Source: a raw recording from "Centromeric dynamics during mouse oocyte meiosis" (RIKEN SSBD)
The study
A collection of confocal time-lapses of mouse oocytes in meiosis, made to examine SUMO, PIAS ligases, Sgo2 and PP2A at centromeres, and centromeric cohesion. Oocytes expressing mNeonGreen-PIAS1(dn)-CENP-C and oocytes expressing mNeonGreen-CENP-C without PIAS1(dn) were both recorded.

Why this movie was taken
It is one of several recordings of Sgo2+/+ oocytes expressing mNeonGreen-PIAS1(dn)-CENP-C. PIAS1(dn) is the dominant-negative C350S form of this SUMO ligase; CENP-C targets it to kinetochores. Left panel: fluorescence, the fusion in green and H2B-mCherry (chromosomes) in magenta, a maximum projection of 21 planes 1.2 µm apart, so depth is lost and objects at different heights overlap. Right panel: transmitted light, middle plane only. Field 30 µm, 0.068 µm per pixel; 300 frames about 1.81 min apart, 0 to 540.4 min. The stage at the first frame is not recorded, and no treatment during filming is stated. 62 frames are missing and black. Whole-field jumps are probably microscope re-centring. Images are smoothed, gamma 0.8, with fixed contrast per channel; bleaching is uncorrected, so fading green need not mean loss of protein.

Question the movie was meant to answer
How do the chromosomes and the kinetochore-targeted fusion behave over about nine hours of meiosis when dominant-negative PIAS1 is directed to kinetochores?

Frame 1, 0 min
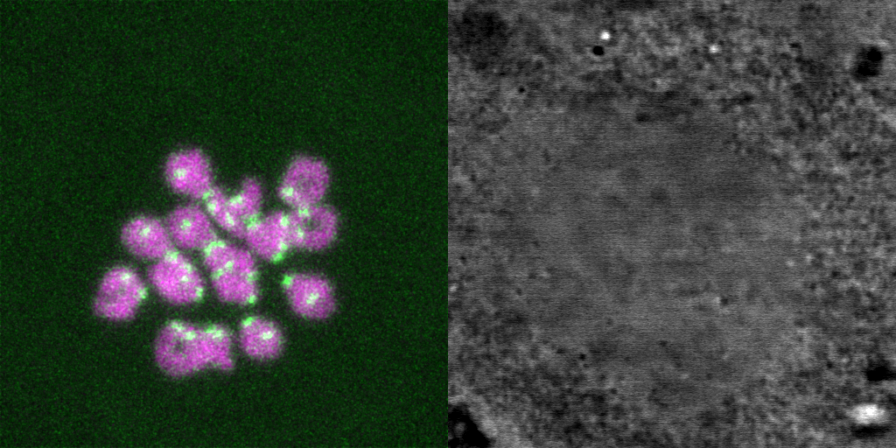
A mouse oocyte in meiosis I should carry 20 bivalents, each made of two homologues held together by crossovers and by cohesin along the sister arms. Normally the two sister kinetochores of a homologue act together and spindle microtubules pull the homologues toward opposite poles. At anaphase I separase cuts arm cohesin, while Sgo2 and PP2A shield centromeric cohesin so that sisters stay joined until meiosis II. SUMO ligases such as PIAS1 may regulate centromeric proteins. Here CENP-C carries inactive PIAS1 to kinetochores, where it probably competes with the active ligase; the test is whether alignment, segregation or sister cohesion then changes. The oocyte has Sgo2, so it can still recruit that protector.

The chromosomes are already condensed into compact bodies, some with a hollow centre, as expected of bivalents. Fewer than 20 can be told apart because they overlap in projection. The fusion sits in discrete foci on them, often two or more per body, so targeting to kinetochores has worked. The bivalents are scattered over about 19 by 15 µm without a plate, within a smooth, granule-poor zone that lacks a sharp nuclear envelope. This probably is early prometaphase I, soon after nuclear envelope breakdown; the spindle is unlabelled, so its state is unknown.

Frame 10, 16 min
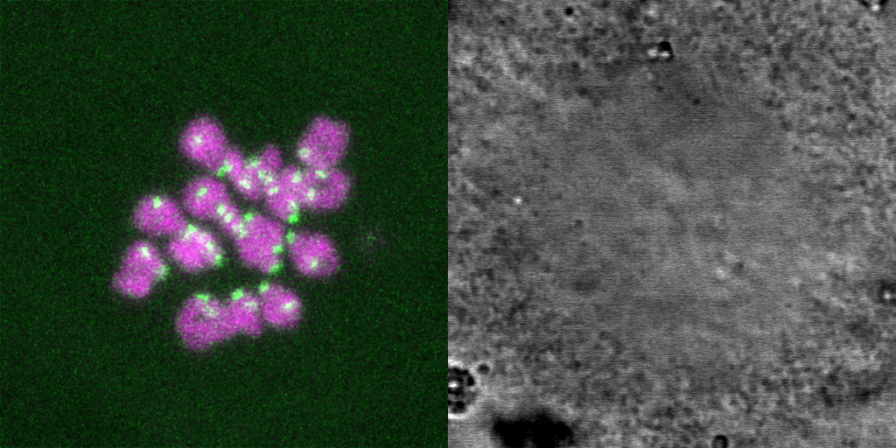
The oocyte is still in prometaphase I: its bivalents turn and jostle but do not congress. The set still spans about 19 µm by 14–16 µm with no plate, and most neighbours keep their places. Small local moves stand out from the shared drift. In the middle, bivalents tilt and their foci rearrange within minutes, while at the lower edge a rounded bivalent closes on the pair beside it.

Many outer bivalents hold their fusion foci on the side facing the middle of the group, with arms outward, and this orientation persists. In normal mouse oocytes, microtubules early in prometaphase I form a spherical spindle, and chromosomes move along its surface (PMC12457643). The same is probably happening here, with short-lived contacts causing the jostling, although the unlabelled microtubules leave this unproven. The fusion stays concentrated at the kinetochores and no homologues visibly part. Sixteen minutes is too short to call the lack of alignment a defect, since prometaphase I normally lasts hours.

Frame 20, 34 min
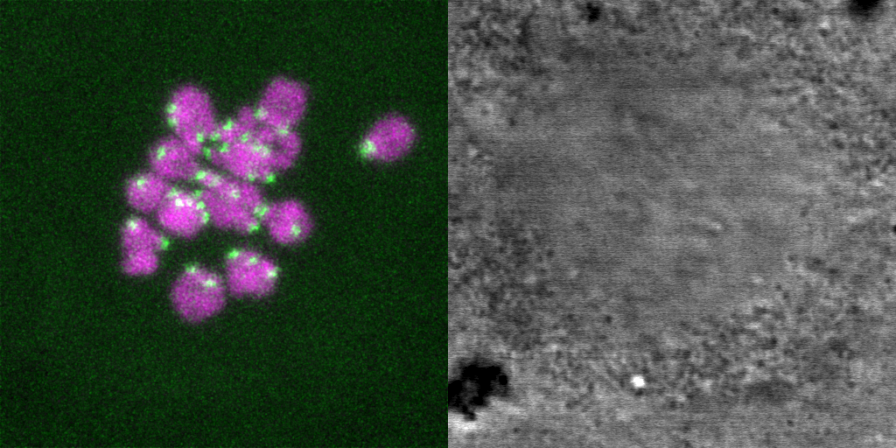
The oocyte remains in prometaphase I, and one bivalent lies well apart from the rest. It was probably not ejected: at 16 min a faint fusion focus already marked its place, so it most likely lay at the edge of the imaged depth and drift brought it into view by 20 min. With it, the chromosomes span about 22 µm. This outlier keeps its kinetochores facing the group but does not rejoin it, suggesting that any microtubule pull on it is weak or opposed.

The other bivalents keep exchanging small positions around the crowded centre. The main group narrows gradually, from about 16 to 13 µm across between 13 and 34 min; the assembly may be rotating or contracting, and depth loss hides which. At its lower edge, the middle of three bivalents leaves the large rounded one by 31 min and merges in outline with its smaller neighbour, by overlap or tilting. No plate forms, and the fusion stays at kinetochores. This is still too early to infer a defect.

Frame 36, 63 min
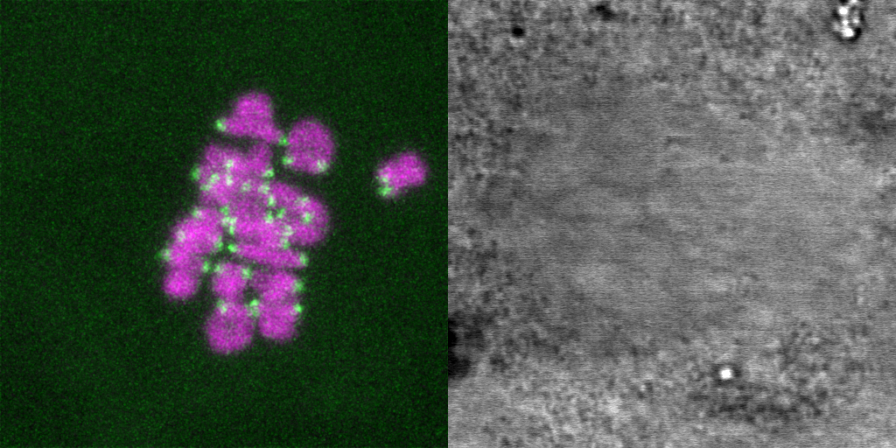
The oocyte's bivalents are becoming organised along a shared axis, probably as the spindle turns bipolar. Their assembly now forms a narrower band, about 11 µm across and 17–18 µm long, and several bivalents hold separate fusion foci toward opposite sides of it. One below the centre stretches to about 5 µm with foci at both ends, as expected when homologous kinetochores are pulled apart while crossovers and arm cohesion hold. Tilting could add to this apparent stretch.

Many end bivalents still point their kinetochores inward and arms outward. In normal mouse oocytes such bivalents form a belt around the spindle; this band may be one seen nearly edge-on. A lateral bivalent, still apart at 54 min, is drawn against its neighbours by 58 min. The outlier swings farther out, then back by 63 min, but stays separate with its foci toward the group; it may lie near a pole. The fusion stays at kinetochores and no homologues visibly separate, so prometaphase I is progressing despite PIAS1(dn).

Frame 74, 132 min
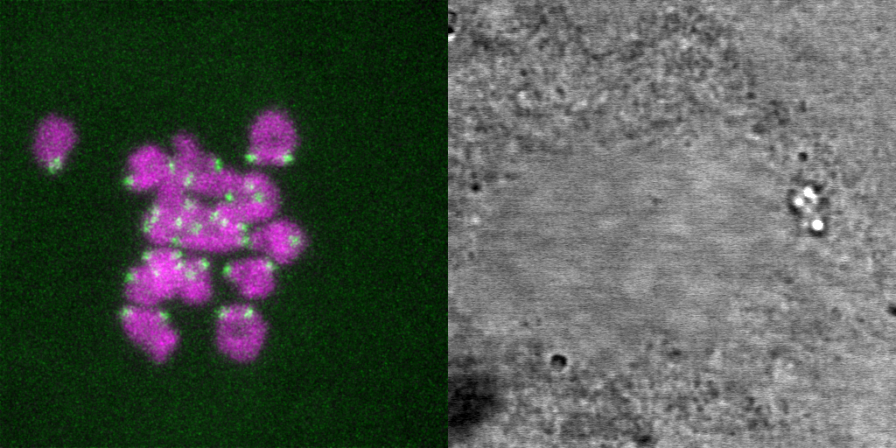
The oocyte is still in prometaphase I: it recovers its first outlier within minutes, and its bivalents increasingly share one axis without gathering into a plate. From 65 to 69 min the outlying bivalent moves in, foci leading, until it lies among the others. By 72 min it is elongated parallel to its neighbours, with foci at opposite ends. Capture by spindle microtubules followed by biorientation would produce this.

From 80 min another bivalent appears beyond the opposite side of the group, first small and faint and then brighter. It probably entered the imaged depth as the spindle tilted, since the first outlier can be followed into the group. It lies 9–13 µm from the group's centre through 132 min, uncongressed, with its foci toward the group.

End bivalents persistently hold two fusion foci side by side near the centre line, arms outward, and others carry foci at opposite ends along one direction. The granule-poor zone is also longest that way. Together these fit homologous kinetochores facing opposite poles of a bipolar spindle, though foci alone cannot prove attachment. Orientation outpaces alignment: gaps open among the lower bivalents, then partly close, and the main group remains about 12–13 µm by 19 µm. No homologues part, and a PIAS1(dn) effect cannot be separated from normal slow congression.

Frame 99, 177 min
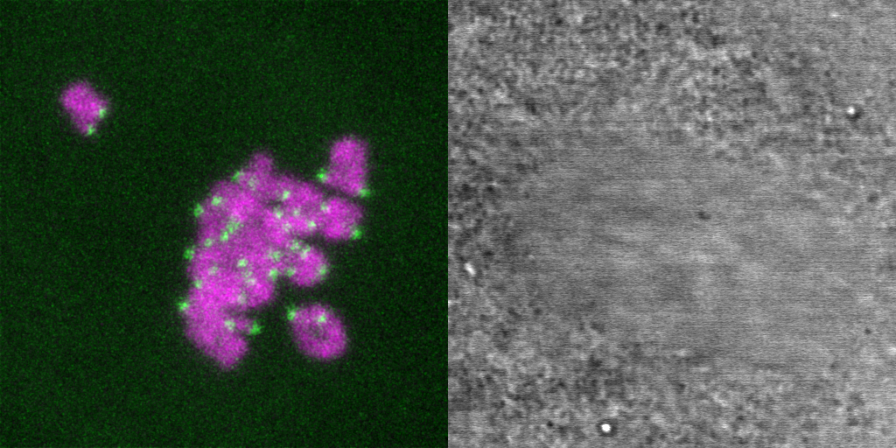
The oocyte's bivalents are partly congressing: the gap between the central and lower bivalents closes by 146 min, and many now form a continuous, curved band. Separate fusion foci line one edge of this band, with others deeper inside, as expected when homologous kinetochores face opposite poles. It is not yet a metaphase plate, because several bivalents on the far side still protrude, so the whole group is still about 12–13 µm across. One of these holds foci at opposite ends, suggesting biorientation ahead of alignment.

The upper lateral bivalent narrows from a round body to a tapered one, its foci moving from about 2.6 to 3 µm apart. Tension would do this, but so would turning: its kinetochore axis tilts roughly 20° as the assembly rotates, probably with the spindle.

The outlier is left farther behind, from about 12 to 16 µm from the group's centre. It turns so that both foci still face the group, suggesting it is not bioriented. No homologues part, so prometaphase I continues, with no clear PIAS1(dn) effect.

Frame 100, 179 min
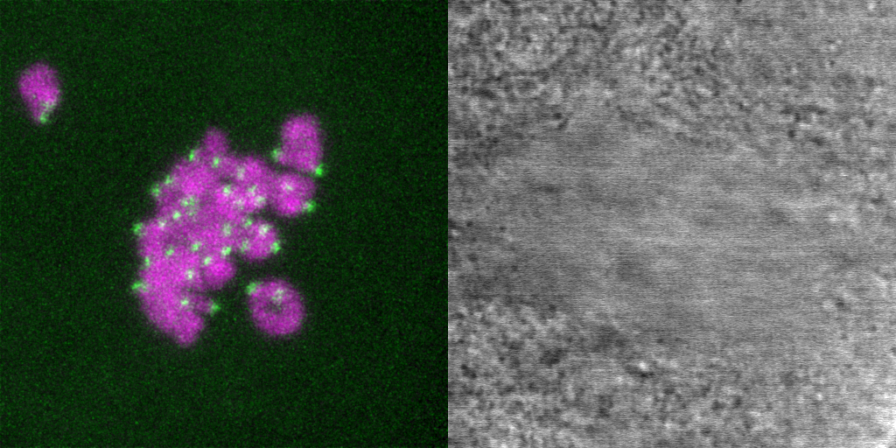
The oocyte remains in prometaphase I, and these two minutes bring no measurable congression. The bivalents keep almost all their relative positions despite a whole-field jump of about 3.5 µm, most likely microscope re-centring, so the jump says nothing about spindle migration. The upper lateral bivalent still spans about 3 µm between its foci along the same axis. This steadiness fits a stable attachment to opposite poles, but cannot prove tension.

The lower ring-shaped bivalent also stays apart, with both its foci facing the group. It probably has not bioriented, although depth could hide part of their separation.

The outlier moves most relative to its neighbours. It turns so that its two foci, previously separate along one side, now nearly overlap at the end nearest the group. It remains about 16 µm from the group's centre, so it is rotating without being recovered, as weak or one-sided microtubule contacts would allow. The fusion stays at kinetochores, and no homologues visibly separate.

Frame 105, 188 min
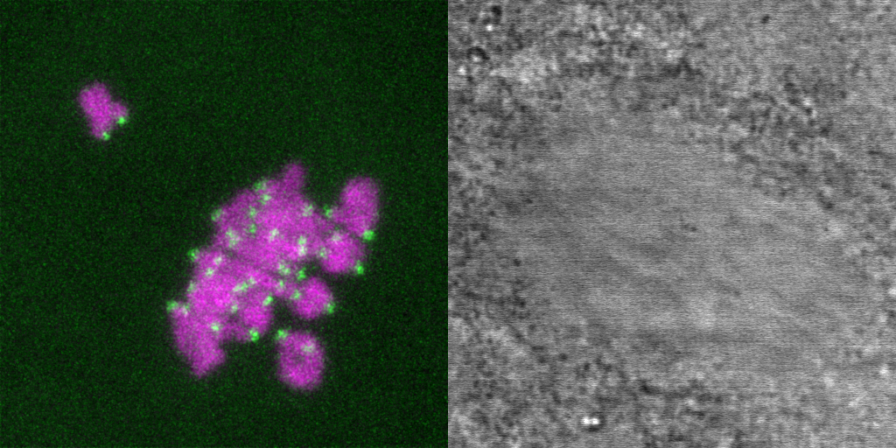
The oocyte is still in prometaphase I, and two lateral bivalents become better oriented without joining a plate. In the pair just below the upper lateral bivalent, the clearest foci are about 1.6–1.7 µm apart at 184 min but lie 2.4–2.7 µm apart on opposite sides by 188 min, nearly parallel to the steady 3 µm axis of the upper lateral bivalent. Homologous kinetochores pulled toward opposite poles would produce this, though turning out of the depth axis would too. The granule-poor zone lies roughly along the same tilted direction, as expected if the spindle sets it.

The lower ring-shaped bivalent narrows and loses its hollow after 184 min, but its foci stay about 2 µm apart, both toward the group, so it has probably tilted rather than stretched.

The outlier's foci separate again to about 1.5 µm, still both facing the group from roughly 16 µm away. This fits turning, not biorientation or recovery. No homologues visibly part.

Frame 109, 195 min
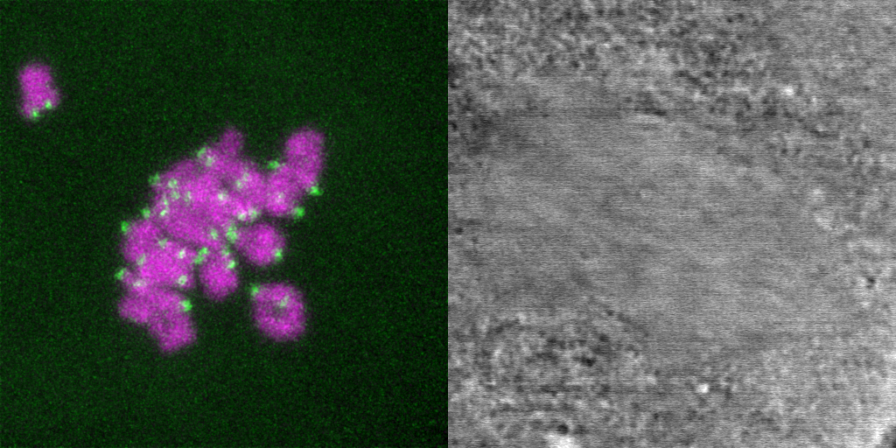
The oocyte is still in prometaphase I, and its band of bivalents loosens rather than tightening into a plate. The band is nearly unchanged at 190 min, but by 195 min gaps separate several lower bivalents. One protrudes with its visible foci at the inner end and its arms outward. The congression seen by 177 min is therefore either reversible or was partly an effect of overlap: a turning assembly could reveal such gaps without real separation.

Biorientation looks steadier than alignment. The upper lateral bivalent still spans about 3 µm between foci on nearly the same axis, as expected if opposing pulls on its homologues stay balanced.

The lower ring-shaped bivalent regains its hollow while its foci remain about 2 µm apart on the group-facing side, supporting the earlier reading of tilting rather than stretching. It does not approach its neighbours. The outlier also stays about 15–16 µm from the group's centre, foci inward. No homologues visibly part, and slow alignment still cannot be attributed to PIAS1(dn).

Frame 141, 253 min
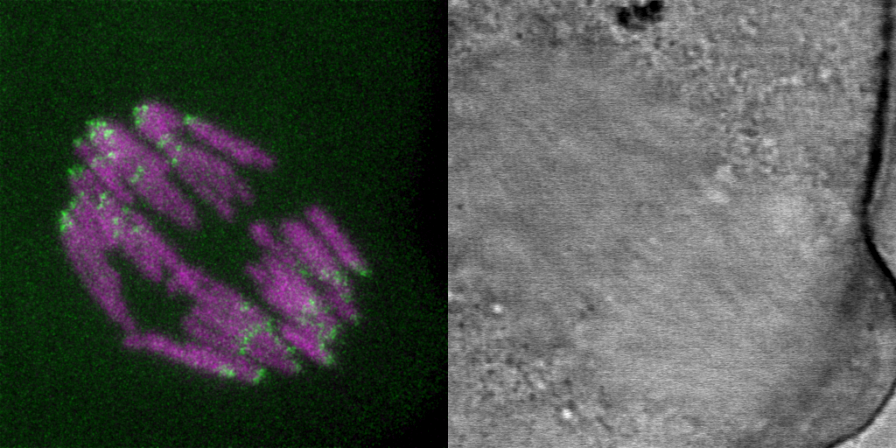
The oocyte tightens its band of bivalents, then enters anaphase I abruptly at about 248–249 min, so PIAS1(dn) at kinetochores has not prevented homologue separation. The lower ring-shaped bivalent joins between 206 and 215 min, while the band narrows from about 13.5 to 9 µm; the loosening at 195 min was therefore transient or due to viewing angle. Kinetochores then protrude along both edges, as expected of bioriented bivalents under tension. The group looks broader again by 244 min, perhaps through tilt.

At 248 min the bivalents are still intact. By 249 min two sets of fusion foci have moved about 11 µm apart, and by 253 min about 16 µm, with arms trailing between them, implying that separase has cut arm cohesin. Some trailing arms still meet near the middle, through incomplete separation or overlap. Sister cohesion cannot be judged in these crowded foci.

The outlier drifts from about 17 to 11 µm from the group's centre between 210 and 244 min, but is still apart at 249 min, on the far side from the cortex. One unaligned bivalent therefore did not block anaphase; mouse oocytes respond only weakly to a few misaligned chromosomes (PMC3898714). The chromosomes have moved from roughly 20 to 13 µm from the cortex by 244 min, consistent with spindle migration, and the cortex beside the leading set already bulges at 248 min, probably starting a polar body.

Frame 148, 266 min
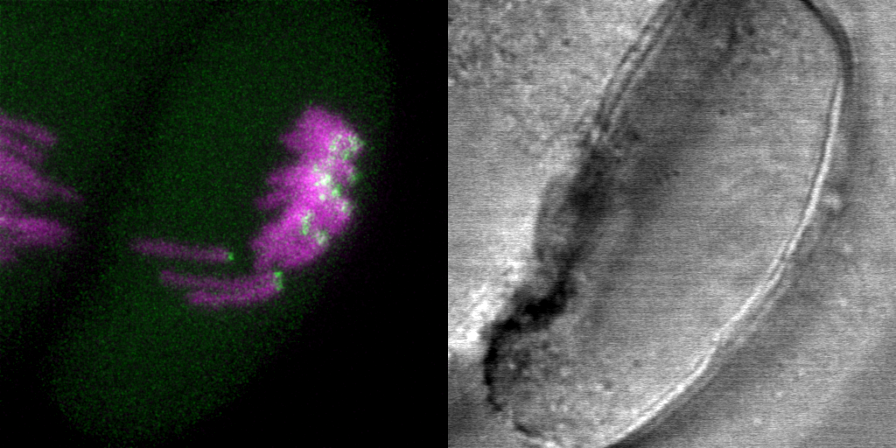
The oocyte separates most homologues and extrudes a first polar body, so PIAS1(dn) at kinetochores prevents neither. At 255 min trailing arms still link the two chromosome sets, whose kinetochores are about 17 µm apart. By 258 min they are about 20 µm apart and a large polar body already stands off from the oocyte across a fluorescence-poor cleft, which trailing arms still bridge. By 262 min no chromatin visibly crosses it and one set lies wholly in the polar body. Spindle elongation and the actomyosin ring probably drove this; complete abscission cannot be judged.

Most polar-body chromosomes then pack together, foci toward the outer cortex. Two or three at one end keep long arms trailing toward the oocyte, but stay clear of the cleft by 266 min, so they lag without being caught by it. Foci in the packed set are too crowded to judge sister cohesion.

At 255 and 258 min the outlier lies behind the oocyte set, foci toward it, and the distance between them falls from about 5 to 3 µm as the set moves poleward. It was thus left on the oocyte's side. If its homologues are still joined, the egg may retain both, becoming aneuploid.

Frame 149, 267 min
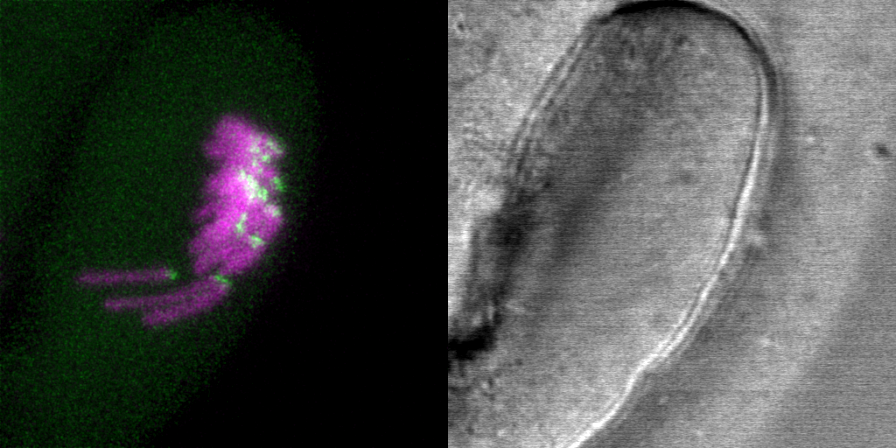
The polar-body chromosomes turn together by roughly 10° in under two minutes, with no clear sign that the stragglers catch up. Both the packed set and the trailing arms tilt the same way. The nearest lagging kinetochore stays about 6 µm from the packed set's bright foci, and its arm remains about 6.5 µm long. Residual spindle microtubules or movement of the polar body could turn them. The oocyte set has only left the field through a re-centring jump of about 5 µm.

Two of the lagging arms converge on adjacent fusion foci, as expected of one dyad: sister arms released by separase but held together at their centromeres. The third arm is thin and carries one small focus. It may be a dyad seen edge-on or a lone chromatid, so premature sister separation remains unresolved. A single such arm could not by itself implicate PIAS1(dn).

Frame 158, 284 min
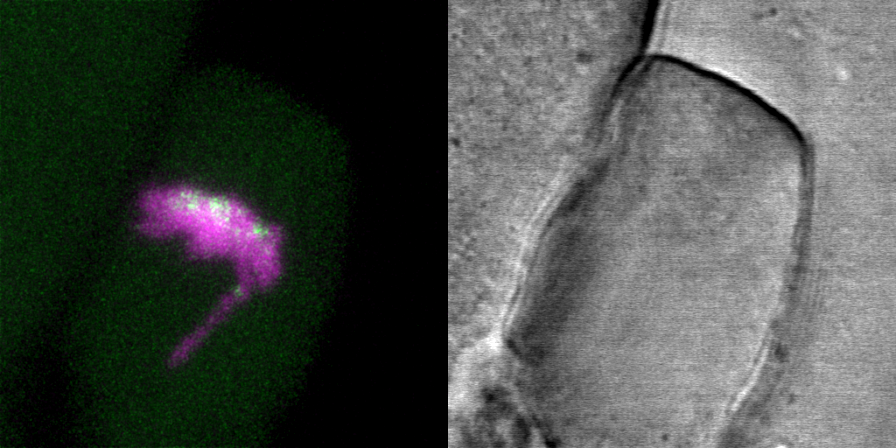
The chromosomes in the polar body keep turning as a set while the stragglers are gathered in. The packed set swings about 70° in 17 min, and the thin trailing arm about 40–45° the same way. The side of the polar body facing the oocyte keeps nearly the same direction, so the chromosomes are turning inside it. Their foci now face its end rather than its outer side. Residual spindle microtubules or cortical flow probably drive this, though neither is labelled.

The two-armed straggler draws in against the packed set, with its arms still visible at 280 min but merged by 284 min; they look shorter, through compaction or tilting. The thin arm stays about 6.5 µm long, but its focus closes from about 6 to 4 µm from the packed foci and reaches the set's edge. Poleward transport thus probably continues after the cleft forms.

The thin arm still shows one focus; a turn in the image plane cannot tell an edge-on dyad from a lone chromatid. With the oocyte's own set out of view, the outlier's fate stays unknown.

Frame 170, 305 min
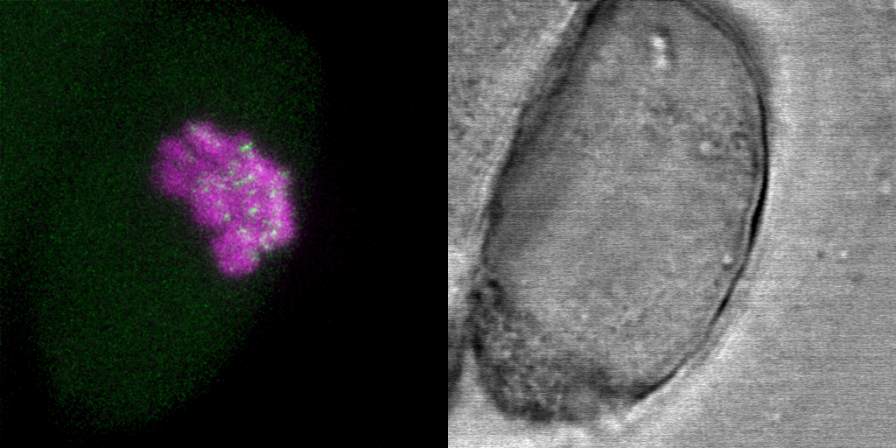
The last straggling chromosome is gathered into the polar-body set, which then becomes a compact, lobed mass. The thin arm stays about 6–7 µm long through 287 min, while its focus becomes hard to pick out at the set's edge. By 291 min a straight arm lies along the set's margin, and by 295 min only short, rounded lobes remain. Poleward movement probably brought it in; compaction, tilting or both could explain the quick loss of arm length. Whether it was a lone chromatid can no longer be resolved.

The fusion foci, previously crowded along one face, now spread across a broader set. The set has probably tilted toward face-on, so this does not show sisters separating. Its long axis also swings back about 25°, so the earlier turning was not steady. From 295 to 302 min the gap between chromosomes and outer cortex narrows from about 4 to 1 µm as the polar body rounds and shifts. The oocyte's own chromosomes remain out of view.

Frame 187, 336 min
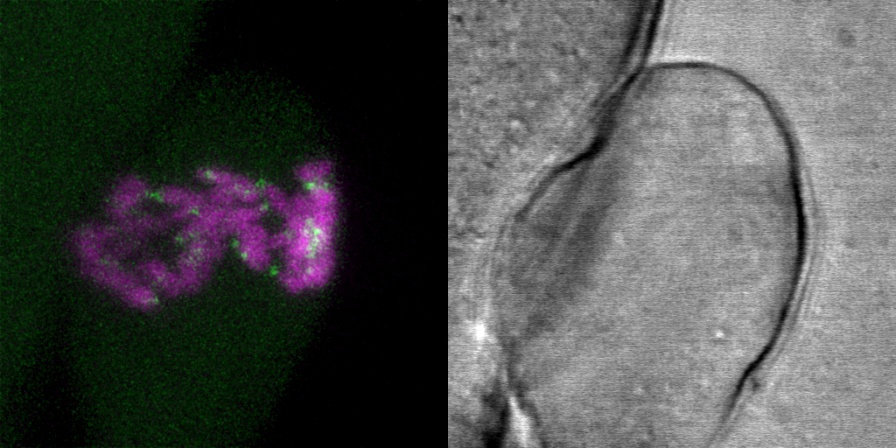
The polar-body chromosomes unpack after telophase and spread through its cytoplasm. Lobes and gaps appear by 311–316 min, the set opens into a hollow ring by 322 min, and the ring then deforms into a loose chain. Its longest dimension grows from about 11 to 17–18 µm, so it does more than tilt. The ring may be the anaphase disc seen face-on, but the later stretch implies real rearrangement.

The chromosomes stay condensed and no nucleus forms, so the compact mass at 305 min was a passing stage. Microtubules that persisted or reassembled in the polar body, or cortical flow, could be spreading these chromosomes; neither is labelled. Between 331 and 336 min the polar body's oocyte-facing side becomes notched and bulges, suggesting cortical contraction.

Many fusion foci now stand apart, and one small chromosome body with about two foci lies alone at 331 min. It could be a dyad, but overlap prevents counting, so neither sister separation nor a PIAS1(dn) effect can be inferred.

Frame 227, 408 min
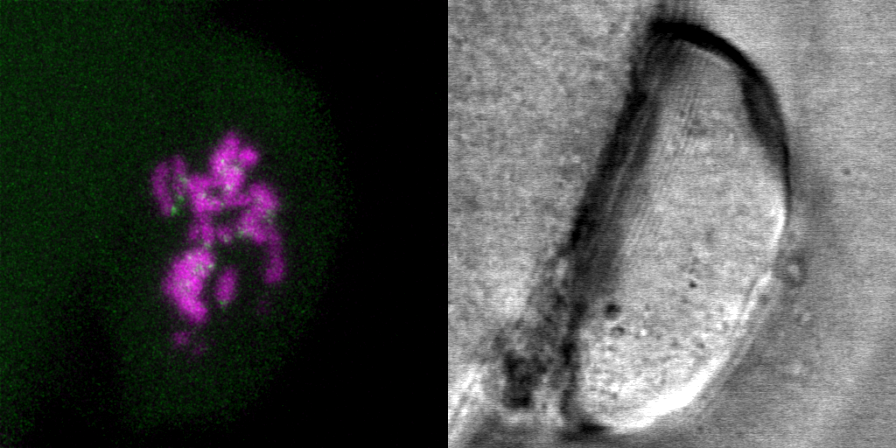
The polar-body chromosomes first reshuffle, then settle while staying condensed and without forming a nucleus. Through 372 min the set changes from a broken ring to two linked clusters to a looser group. From 385 min individual chromosomes keep their places, so whatever was moving them, perhaps microtubules or cortical flow, has weakened or become balanced. The set narrows from about 12 to 9 µm between 385 and 408 min as the polar body also flattens along the oocyte; confinement beneath the zona, or turning, could explain both.

The spreading makes some chromosomes readable. On the oocyte-facing side two nearly parallel arms about 4 µm long lie beside each other from 385 min, but they do not share one focus. The outer arm carries a single focus at its end, about 1–1.5 µm from the nearest focus on the inner arm, which has a second one higher up. They could be sisters held loosely at their centromeres, or two separate chromatids, so they do not show whether centromeric cohesion survives PIAS1(dn). A small isolated body is equally ambiguous.

Condensed chromatin, probably the oocyte's own, reappears at the field edge. At 372–383 min it forms at least two bodies 5–7 µm apart, so not all of it lies in one compact plate; one body could be the outlier, but too little is visible to judge meiosis II. Dimming foci could be bleaching.

